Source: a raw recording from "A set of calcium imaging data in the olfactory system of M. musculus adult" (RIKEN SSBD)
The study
The authors use in vivo two-photon GCaMP imaging at several levels of the adult mouse olfactory system (sensory neuron cell bodies, their axon terminals in olfactory bulb glomeruli, mitral/tufted cells) to compare activity during nasal airflow and during odors.

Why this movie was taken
It is one trial (field posterior2, trial 4) of a series in which the same field is recorded at airflow rates of 50 to 300, probably mL/min; here the rate is 300. GCaMP (variant not recorded) reports calcium in olfactory sensory neuron axon terminals in glomeruli. Both panels show the same 509 x 509 µm field, 1.99 µm per pixel. Left: fluorescence in gray, fixed contrast. Right: dF/F against the mean of 0-9 s (black no change; red, yellow, white increases of 12, 32, 60% or more; blue, cyan decreases of 10, 20%). 104 frames, 0.429 s apart, 0 to 44.2 s, 3-frame running mean. Stimulus times are not recorded; onset at about 13 s is only inferred from other trials, and the end is unknown. Motion and bleaching are uncorrected, and the scan is too slow to resolve sniffs.

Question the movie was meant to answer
Does calcium in the sensory axon terminals change during nasal airflow at this rate and, if so, in which glomeruli, when and in which direction?

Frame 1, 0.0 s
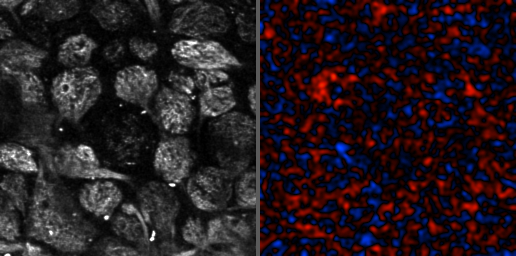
Sensory axons fill this patch of the olfactory bulb surface with about thirty glomeruli, seen as rounded, fibrous GCaMP-labelled tangles separated by dark gaps. The gaps probably hold unlabelled juxtaglomerular cells and vessels, and the tapering strands entering some tangles are probably axon bundles arriving from the nerve layer. From other work, each glomerulus collects axons of neurons expressing one odorant receptor. Spikes open calcium channels in their terminals, driving glutamate release onto mitral and tufted cells, while local interneurons can suppress that entry through GABA-B and D2 receptors. Many of these neurons also respond to airflow pressure, probably through the cAMP cascade used for odors, so airflow alone could raise terminal calcium in some glomeruli, and reduced drive or inhibition could lower it in others.

The terminals are now at rest, before the inferred airflow onset. The dF/F map is a fine mosaic of small rises and falls that mostly ignores glomerular borders, as expected of noise. One large glomerulus, with a small ring-like structure inside, is slightly raised along one side, perhaps from spontaneous activity or slight movement. Glomeruli differ in resting brightness, which could reflect GCaMP expression, axon density, focal depth or basal calcium, so brightness alone does not rank their activity.

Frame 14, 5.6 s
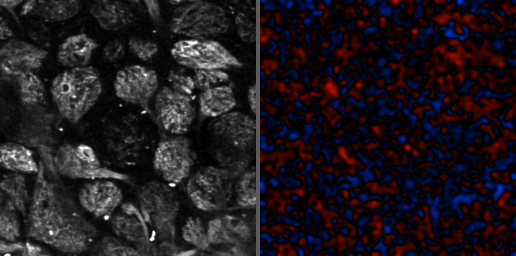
The terminals stay at rest: no glomerulus as a whole builds or holds a calcium change over these 5.6 s, still before the inferred airflow onset. The rise along one side of the large glomerulus with the ring-like structure fades within about 2 s, turns into a faint decrease, and returns only as a small spot. That suggests a fluctuation around baseline, perhaps uneven spontaneous or breathing-related firing. In the bright part of the tailed glomerulus below it, a thin streak flips from decrease to increase. The tissue moves sideways by no more than about 0.1 µm here, so a small change of focus or uneven activity is likelier than sliding.

These neurons may still be firing, since basal spiking is known from other work, but asynchronous spikes across many converging axons would average into a steady signal. An airflow response should instead fill a glomerulus and persist across frames.

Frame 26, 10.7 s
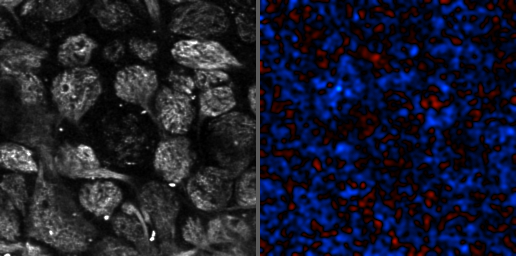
The sensory terminals still show no calcium rise filling a glomerulus, but the large glomerulus with the ring-like structure drifts below its baseline. Its decrease appears by about 8 s and persists, patchily, to 10.7 s, averaging only about 4% with patches near 8%, mostly along the side and top that were raised earlier. Fewer spikes in these axons, or more presynaptic inhibition, would lower terminal calcium this way. Because the fall starts well before the inferred onset, it is more likely a slow spontaneous or breathing-related fluctuation than an airflow response, although the onset time is uncertain.

About half of this dip is shared with the rest of the field, including the gaps, so a common dimming such as a slight focus shift or bleaching contributes much of it. Two other glomeruli show only partial changes: the bright part of the tailed one flips from increase to decrease, and one in the central column pairs a decrease with an increase at its upper edge. Neither fills its terminals as a response should.

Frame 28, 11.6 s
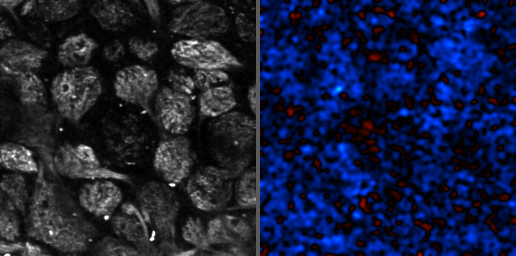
The terminals now dim slightly almost everywhere at once, so most of this change is probably not calcium. Within about 1 s the fall reaches nearly every glomerulus, whatever its receptor, and the unlabelled gaps as well, averaging roughly 3%. A small focus shift or other common dimming fits that better than inhibition or a lull in firing.

The clearest local change is in the bright, spindle-shaped glomerulus, where a patchy decrease visible at 10.7 s spreads to cover most of the tangle at about 5-6%. It exceeds the shared dimming only slightly, so a real fall in its terminal calcium is possible but weakly supported. The rounded glomerulus below and beside it dims no more than the field, and the one with the ring-like structure stays low.

No terminal rises across its outline, and the increase at the upper edge of the central-column glomerulus largely fades. All this still precedes the inferred onset, so it is weak evidence for an airflow response.

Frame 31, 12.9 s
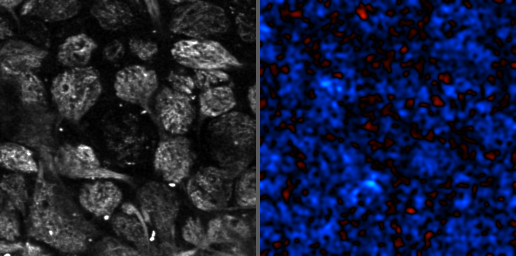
Just before the inferred airflow onset, the sensory terminals still show no calcium rise that fills a glomerulus, and the weak dips change from one glomerulus to the next. In the spindle-shaped glomerulus the decrease turns patchy and weaker by 12.9 s, so it looks like a passing fluctuation. In the lower glomerulus of the central column, a faint decrease appears at about 12.0 s and comes to follow the rounded outline. That would fit slightly less basal firing or calcium entry in that receptor's axons, but it is barely larger than the surrounding dimming.

The large glomerulus stays low, most clearly near its ring-like structure. The rounded glomerulus beneath the tailed one develops a stronger drop, above 10%, but only at its upper edge. A drop confined to one edge is more likely slight movement than inhibition of the whole terminal population. The small rise in the dim central glomerulus shrinks, and its weak labelling makes noise the likelier source.

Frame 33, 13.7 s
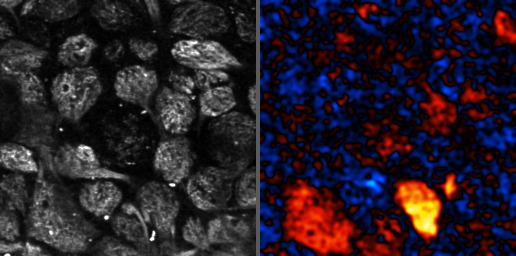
The sensory axons of a few glomeruli are now taking up calcium, in the first changes that fill whole glomeruli. The dim glomerulus beside the curved axon strand rises about 25% on average, up to 40% in places, and the large lower-left one about 10%. Both show patchy rises at 13.3 s and fill their outlines by 13.7 s, which movement would not easily produce.

This fits the inferred airflow onset: many axons carrying one receptor probably start firing together, opening terminal calcium channels. Pressure-sensitive cilia could drive this, but odor traces in the air could too.

The glomerulus at the upper-right edge also rises. Weaker, patchy increases appear in the upper glomerulus of the central column and in the dim central one, where a real response is now more plausible than noise alone. Most others, including the one with the ring-like structure, stay near or slightly below baseline, so recruitment is selective. Line-by-line scanning and frame averaging blur which glomerulus responds first.

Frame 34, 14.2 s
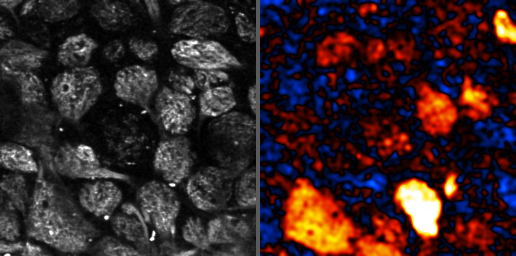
Calcium is still building in the axons of the glomeruli that responded first, while more glomeruli join in. The one beside the curved strand goes from about 25% to 60% or more over most of its area and is now brighter in the raw image. The large lower-left and upper-right-edge ones climb steeply too. Sustained or repeated firing probably adds calcium faster than the terminals clear it, with GCaMP kinetics and frame averaging stretching the rise.

The upper glomerulus of the central column now fills, confirming its earlier weak rise as a response. Its neighbour and one at the lower edge also rise clearly, and three in an upper row rise weakly. Later-appearing glomeruli may have weaker drive or fewer responsive axons, or a truly slower onset.

The dim central glomerulus brightens mainly in spots, perhaps clustered active terminals, though noise remains possible. The ring-structure glomerulus stays near baseline. The first sign of a fall comes in a small glomerulus at the right edge, which drops slightly below its pre-onset level, probably from reduced firing or presynaptic inhibition. The large dim one at the right edge is no lower than just before onset, so its faint dimness is not yet a response.

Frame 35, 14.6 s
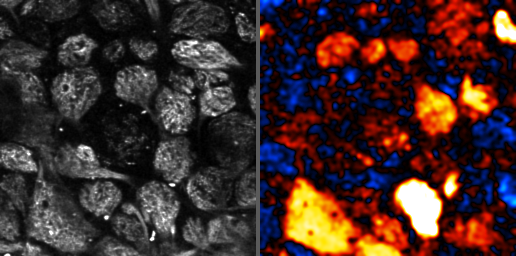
The responding axons keep loading calcium and weaker glomeruli catch up, which suggests the drive is still on and outpacing clearance. The large lower-left glomerulus and the upper central-column one reach about 35% and 25%. The one beside the curved strand passes the map's 60% limit, and its raw fluorescence shows it is still climbing steeply. The three upper-row glomeruli now fill their outlines, and the large upper-right and lower-right ones rise weakly, so recruitment broadens but remains graded, probably by receptor sensitivity.

In the dim central glomerulus, the same few spots strengthen in place, which favors local clusters of active terminals over noise. The central-column neighbour rises in finger-like bands, perhaps because responsive and silent axons lie side by side.

Calcium falls further in the small right-edge glomerulus, to almost 10%, and the bright left-edge one begins to dip. Reduced firing or presynaptic inhibition is plausible for these, since they move opposite to their neighbours. The large dim one at the right edge stays no lower than before onset, so its weak decrease is not evidence of suppression.

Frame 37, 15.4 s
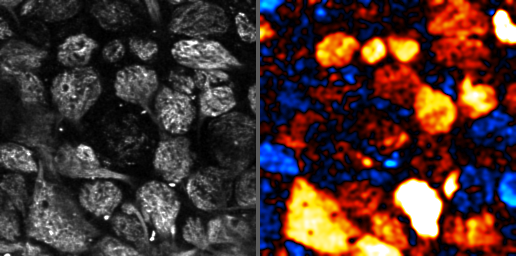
The airflow-responsive axons now separate in time: some glomeruli are still loading calcium while others level off. All three upper-row glomeruli rise, from about 13-18% at 14.6 s to 22-41%, and the smallest goes highest. The large lower-left glomerulus, the upper central-column one and its neighbour barely change after 15.0 s, and in the raw signal even the strongest responder, beside the curved strand, is flattening. Calcium entry there may be nearing balance with clearance, perhaps through receptor adaptation or presynaptic inhibition. Recruitment also reaches the spindle-shaped glomerulus and the rounded one below and beside it, both of which dipped earlier and now fill weakly. The central-column neighbour fills in around its stronger bands, so its seemingly silent axons were probably weakly driven rather than unresponsive.

Calcium meanwhile falls further in the bright left-edge glomerulus and in a small one at the right edge, to about 9-13%, and the rounded one beside the latter newly dips. These glomerulus-shaped falls deepen while neighbours rise, which argues against uniform bleaching and favors reduced firing or presynaptic inhibition. The paired small rise and fall near the tailed glomerulus's process are hard to blame on sliding, since the field has moved only about 0.15 µm, so a focus change or local activity is likelier.

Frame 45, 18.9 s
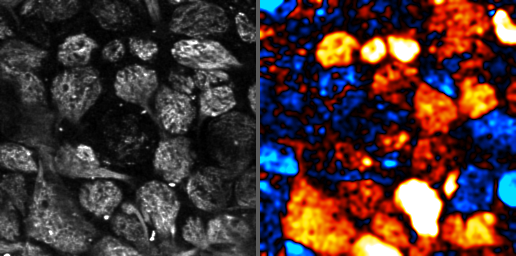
The responding axons now follow different time courses: calcium declines in some glomeruli while it holds or still climbs in others. The large lower-left glomerulus, the upper central-column one and its neighbour each lose about a third or more of their peak rise. The raw signal, which is not capped like the map, shows that the two strongest responders, beside the curved strand and at the upper-right edge, also peak near 15.9 s and have lost roughly a quarter. The rightmost upper-row glomerulus meanwhile nearly doubles and reaches the map's limit, and one at the lower right strengthens. If airflow had simply stopped, all should fall, so drive probably continues. The decliners more likely adapt, perhaps through calcium feedback on the ciliary cAMP cascade, or meet growing presynaptic inhibition within the glomerulus.

The falls deepen to the map's 20% limit in the small right-edge glomerulus and one cut off at the upper-left corner, and to about 12% in the left-edge one. A small glomerulus wedged between the upper central-column one and its neighbour also drops about 10%. Its border with active terminals invites lateral inhibition. However, GABA-B control of these terminals is tonic or driven from within the glomerulus (PMC8578712), so loss of tonic firing is at least as likely. The ring-structure glomerulus dips again in its upper part, where earlier drift makes an airflow effect uncertain.

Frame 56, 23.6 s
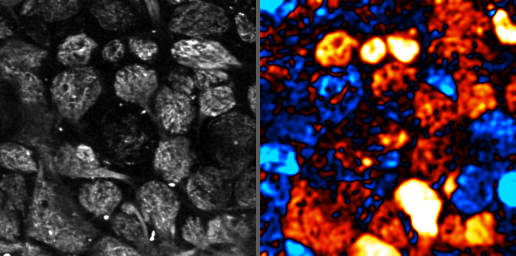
The sensory axons are settling into a sustained but partly adapting response, with no abrupt collective fall that would mark the end of airflow. Calcium keeps declining slowly in the large lower-left glomerulus and the upper central-column one, to about 10% and patchy, and the latter's neighbour fades too. Though the map still shows the glomerulus beside the curved strand at its limit, its raw signal has steadily slid to little more than half of its peak rise, and the upper-right-edge one matches it. The leftmost upper-row glomerulus loses over a quarter and the lower-edge one about a fifth, whereas the other two upper-row ones hold near their peaks. Such differences could come from receptor adaptation at each neuron's own drive level, or from presynaptic inhibition of unequal strength.

Calcium levels off, very low, in the small right-edge glomerulus and falls further in the left-edge one, to about 15%. The wedged glomerulus also keeps falling while both active neighbours fade. This weakens the case for inhibition from adjacent terminals: loss of tonic firing, or slow GABA-B inhibition, fits better. The ring-structure glomerulus stays weakly low, but dim tissue nearby darkens too, so focus drift may exaggerate its fall.

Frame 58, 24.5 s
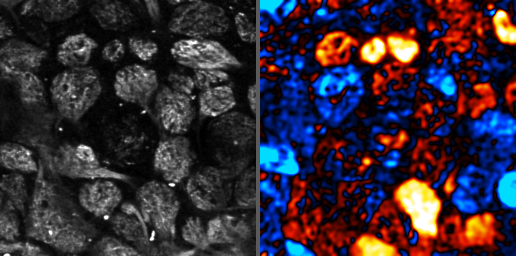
The airflow-driven axons now all lose calcium faster together. Several were already fading, but this shared acceleration suggests that the drive stopped or dropped sharply near 24 s, about 10-11 s after the inferred onset. The glomerulus beside the curved strand loses calcium several times faster than before and drops below the map's limit over much of its area. The two upper-row glomeruli that had been holding turn down as well, the lower-edge one weakens, and the weak central-column responses break into patches. Firing probably falls across axons with different receptors at once, and pumps then clear calcium faster than channels admit it. Frame averaging and GCaMP decay blur the moment.

The strongly suppressed glomeruli stay low, so they show no release yet; slow GABA-B action or delayed return of tonic firing could explain this. The ring-structure glomerulus and the dim tissue beside it darken further. The darkest gaps lose the glow they gained during the response but do not fall below rest, so a general focus loss explains little of this collapse.

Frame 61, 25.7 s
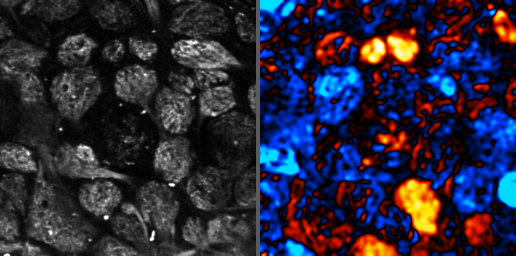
The airflow-driven axons keep clearing calcium, which supports a drop in drive near 24 s, but they do so unevenly. The glomerulus beside the curved strand falls to roughly 20-35%, losing over half of its rise in about 2 s, and the lower-right one is down to a patch of about 10%. The leftmost upper-row glomerulus breaks into weak patches, whereas the smallest of that row loses only about a quarter of its rise and the rightmost about 40%. Clearance alone after an abrupt silence should give more similar fractional falls, so some axons probably keep firing, perhaps from lingering ciliary cAMP or breathing-related drive. Slow GCaMP decay adds to the tail.

The weak responses in the spindle-shaped glomerulus and the rounded one beside it are now gone, and the former dips slightly, within the range of its earlier drift.

Calcium begins a slight, patchy recovery in the suppressed left-edge glomerulus, perhaps as inhibition eases or tonic firing returns. The small right-edge one shows no recovery even in the raw signal, so release from suppression does not start everywhere at once.

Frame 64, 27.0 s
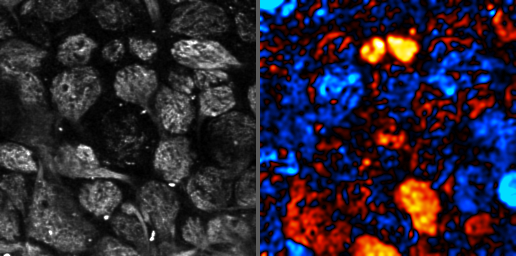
The sensory axons are now relaxing in both directions, which fits the airflow drive having ended: active terminals keep clearing calcium while suppressed ones regain it. The glomerulus beside the curved strand declines further, to about 20%, and the lower-right and upper-right-edge ones weaken. In the upper row, the smallest glomerulus loses about a quarter of its remaining rise while its right-hand neighbour barely changes, so that neighbour's axons probably still fire or clear calcium more slowly.

In the left-edge glomerulus the fall shrinks to scattered patches, about 5% overall, and the wedged one recovers too. The small right-edge one still saturates the map, but its raw signal has begun to climb. Slow GABA-B inhibition easing or tonic firing resuming could do this, at a different pace in each glomerulus.

The large lower-left glomerulus, which was fading, rises again, but only by a few percent, with patches near 12%. Relief from presynaptic inhibition or returning breathing-related drive could cause such a rebound. The dim tissue above the left-edge glomerulus also brightens back, so a shared focus change may add a little.

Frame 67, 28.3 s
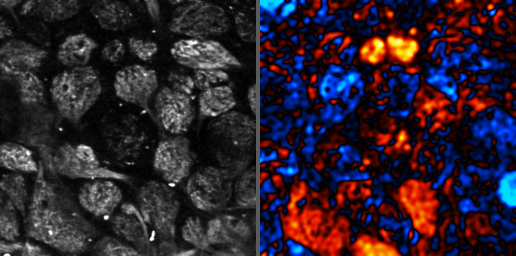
The airflow-driven axons keep clearing calcium while most suppressed ones return toward baseline, so the system is relaxing at a different pace in each glomerulus. The one beside the curved strand falls to about 14%, and the lower-right one breaks into faint patches. The two strong upper-row glomeruli each lose about a fifth of their remaining rise, so they are decaying but more slowly, probably because some firing persists there or clearance is slower.

Calcium is back at baseline in the left-edge glomerulus and nearly so in the rounded one near the right edge. The small right-edge one has regained only about a quarter of its fall, and the wedged one stays partly low, suggesting inhibition or lost tonic firing lifts unevenly.

The rebound in the large lower-left glomerulus strengthens to about 8%, and the upper central-column one joins with a similar, patchy rise. Both had faded during airflow, so relief from presynaptic inhibition or returning breathing-related drive is plausible. The ring-structure glomerulus and nearby dim tissue also brighten back, but the field has not slid back to its earlier position, so returning activity or a focus change is likelier than reversed sideways movement.

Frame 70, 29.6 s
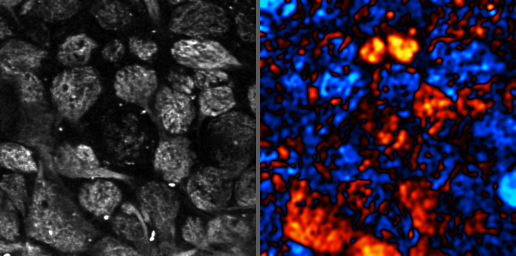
The sensory axons are diverging after airflow: the driven terminals keep clearing calcium, while some that had faded during airflow take it up again. The glomerulus beside the curved strand falls to a patchy 7% or so, and the two strong upper-row ones decay only slowly, so residual firing or slow clearance there continues.

In the upper central-column glomerulus, a patchy rise fills most of the outline by 29.2 s and holds near 10%, with spots near 20%. Its neighbour rises weakly, and the large lower-left one keeps its rebound. Much of the field, including the spindle-shaped glomerulus, dims slightly meanwhile, so a general brightening or reversing focus shift now explains these rises less well. Relief from presynaptic inhibition, receptors recovering from adaptation or returning breathing-related drive fits better.

Calcium stays near baseline in the left-edge glomerulus, and the wedged one is almost recovered. The small right-edge one still retains more than half of its fall, so suppression outlasts the response there.

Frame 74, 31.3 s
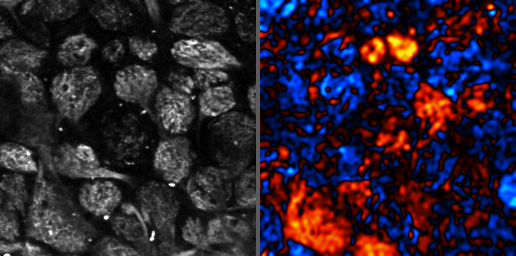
The sensory axons continue returning toward rest, and airflow-driven and late-rising glomeruli now clearly part ways. Terminals beside the curved strand clear to a faint, patchy residue near baseline, about 7 s after drive dropped. The two strong upper-row glomeruli barely change, so residual firing or slow clearance there becomes more plausible than GCaMP decay alone.

Calcium stays up in the upper central-column glomerulus and fills more of its lower part, its neighbour rises further, and the large lower-left one becomes fuller, all by only about 8-13%. Such persistence suggests renewed firing, perhaps from breathing-related drive or relief from presynaptic inhibition. The dim central glomerulus stays raised in the same few spots, supporting local active terminals.

The small right-edge glomerulus continues to recover and has now regained over half of its fall, fitting slowly lifting inhibition or returning tonic firing. Dimming also eases in the large right-edge and spindle-shaped glomeruli, so a small focus shift may assist.

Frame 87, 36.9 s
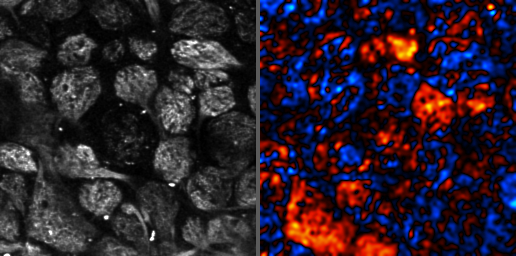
The sensory axons still hold two kinds of activity about 13 s after airflow drive dropped: a slow decay in the last driven terminals and a lasting rise in the late group. The two strong upper-row glomeruli now part. The smaller falls to a faint 5-7%, while its neighbour dips near 34 s, rises again by 36 s and still holds about 20-25%. Indicator decay or slow clearance cannot by itself make calcium rise again, so residual firing in that receptor's axons is likely, although other glomeruli dip slightly at the same moment.

Calcium stays near 10% in the upper central-column and large lower-left glomeruli, and the former's neighbour dips then rises again. Such persistence favors ongoing, perhaps breathing-related firing over a brief rebound, but drift from the early baseline remains possible.

The small right-edge glomerulus has regained about three quarters of its fall. In the bright part of the tailed glomerulus, a decrease of roughly 5-10% now keeps its outline throughout. Lowered terminal calcium is possible there, though the field lies about 0.7 µm from its early position, so movement remains a candidate.

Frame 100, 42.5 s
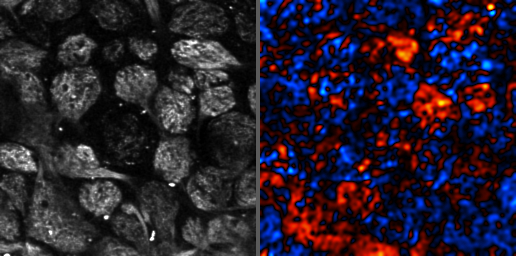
The sensory axons have not fully returned to their early baseline about 18 s after airflow drive dropped. In the large lower-left glomerulus calcium becomes patchy near 38.6 s, refills by 40.8 s and weakens again by 42.5 s. The upper central-column one's neighbour follows the same course. These swings are only a few percent, occur together in several glomeruli, including the unresponsive spindle-shaped one, and resemble the fluctuations before airflow. They therefore point to a shared influence, such as breathing, slight focus change or brain state, rather than to firing that differs between receptors. The upper central-column glomerulus stays near 10%, so its persistent rise is better evidence of lasting activity.

The last strong upper-row glomerulus eases to about 15%, while its smaller neighbour nears baseline, so residual drive there may finally be waning.

Calcium stays slightly low in the small right-edge glomerulus. The tailed one's decrease persists, leaving lowered calcium or movement possible. The dim central glomerulus's spots largely fade after 37.8 s, so that local activity was not sustained.

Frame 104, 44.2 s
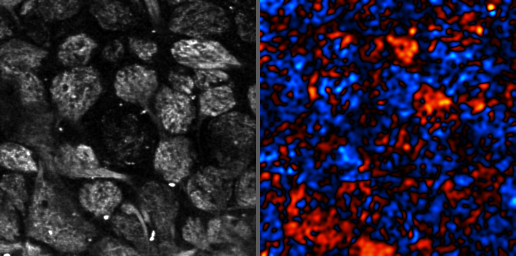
The sensory axons end the recording near rest but not fully back at their early baseline, about 20 s after the airflow drive dropped. Calcium keeps easing in the last strong upper-row glomerulus, to roughly 13%, so its residual firing or slow clearance is still ending. The upper central-column one stays raised by about 8%, mainly in its upper part, and the lower-edge one holds about 13%. The former's neighbour and the large lower-left one are patchy again, within the small swings that the field shares.

Calcium stays slightly low in the small right-edge glomerulus. The tailed one's decrease holds its outline, but lowered calcium and movement remain inseparable.

Overall, this trial supports a selective terminal response from about 13 to 24 s: calcium rose in some glomeruli and fell in others, with different adaptation and recovery. Whether the falls reflect presynaptic inhibition or less firing, and whether pressure alone drove the rises, cannot be settled here.

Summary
Olfactory sensory axons converge on glomeruli, each generally serving one odorant receptor. Their spikes admit calcium, which drives glutamate release, and GCaMP reports that calcium. Until about 13 s the terminals showed only weak fluctuations and a slight dimming shared by the whole field. At 13.3-13.7 s, calcium rose through a few whole glomeruli, most strongly beside the curved axon strand, and more joined by 15.4 s. Responses then diverged. The strongest responders peaked near 16 s and lost over 40% of their rise by 23.6 s, and the large lower-left and upper central-column glomeruli lost more, consistent with adaptation or presynaptic inhibition. Two upper-row ones climbed and held. Calcium meanwhile fell by about 15% in the left-edge glomerulus and beyond the map's 20% limit in the small right-edge one. At 24.0-24.5 s the active terminals lost calcium much faster together, so drive probably stopped or dropped. The strongest responder neared baseline by about 31 s and the left-edge glomerulus recovered by about 28 s; the small right-edge one took longer. Two faded glomeruli rose again by about 10% after 27-28 s, and weak rises persisted to 44.2 s.

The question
Largely answered for where, when and in which direction. Terminal calcium changes selectively, both up and down, from about 13.3 to 24 s. It rises most beside the curved strand, at the upper-right and lower edges and in the upper row; weaker rises occur in the large lower-left and central-column ones. It falls most clearly in the left-edge, small right-edge, upper-left-corner and wedged glomeruli. Frames at 15.4 and 23.6 s show this best, against 0.0 s; 28.3 and 44.2 s show uneven recovery. The map's limits hide the time course of the strongest rises and falls, which the raw fluorescence shows. Three other trials of this field at the same rate repeat the main rises, falls and times, so these are locked to the stimulus. Even the small ring-structure dip near 25 s recurs, though drift may distort its size. In two trials at rate 50 the first rises are as large or larger in several glomeruli but fade sooner, so peak calcium does not simply follow flow rate. Without recorded stimulus times or an odor-free, no-flow control, airflow as the cause is inferred, and pressure cannot be separated from odor traces.

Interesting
1. The large lower-left and upper central-column glomeruli faded during the response, then rose again after it. The lower-left rebound recurs in all four trials at this rate, the other in three. This could be release from presynaptic inhibition, recovery from adaptation or breathing-related firing. The rise is fairly certain, its cause is not. Test with breathing recordings and GABA-B or D2 blockers.

2. Calcium falls outlasted the drive and recovered at different rates, and the wedged glomerulus kept falling while its active neighbours faded. In other work GABA-B inhibition of these terminals is tonic or arises within the glomerulus (PMC8578712), so loss of tonic firing is at least as likely as inhibition from neighbours. I am confident of the strong falls, but not of the mechanism. Test by imaging sensory neuron cell bodies, which terminal inhibition should spare, and by applying the blockers.

3. Two adjacent upper-row glomeruli decayed at different rates, one near baseline by about 42 s while the other stayed near 15% and even rose briefly again at 34-36 s. Residual firing or calcium clearance may differ with receptor identity. I am moderately sure. Test with faster imaging, receptor-tagged axons, and direct axon stimulation to compare clearance.

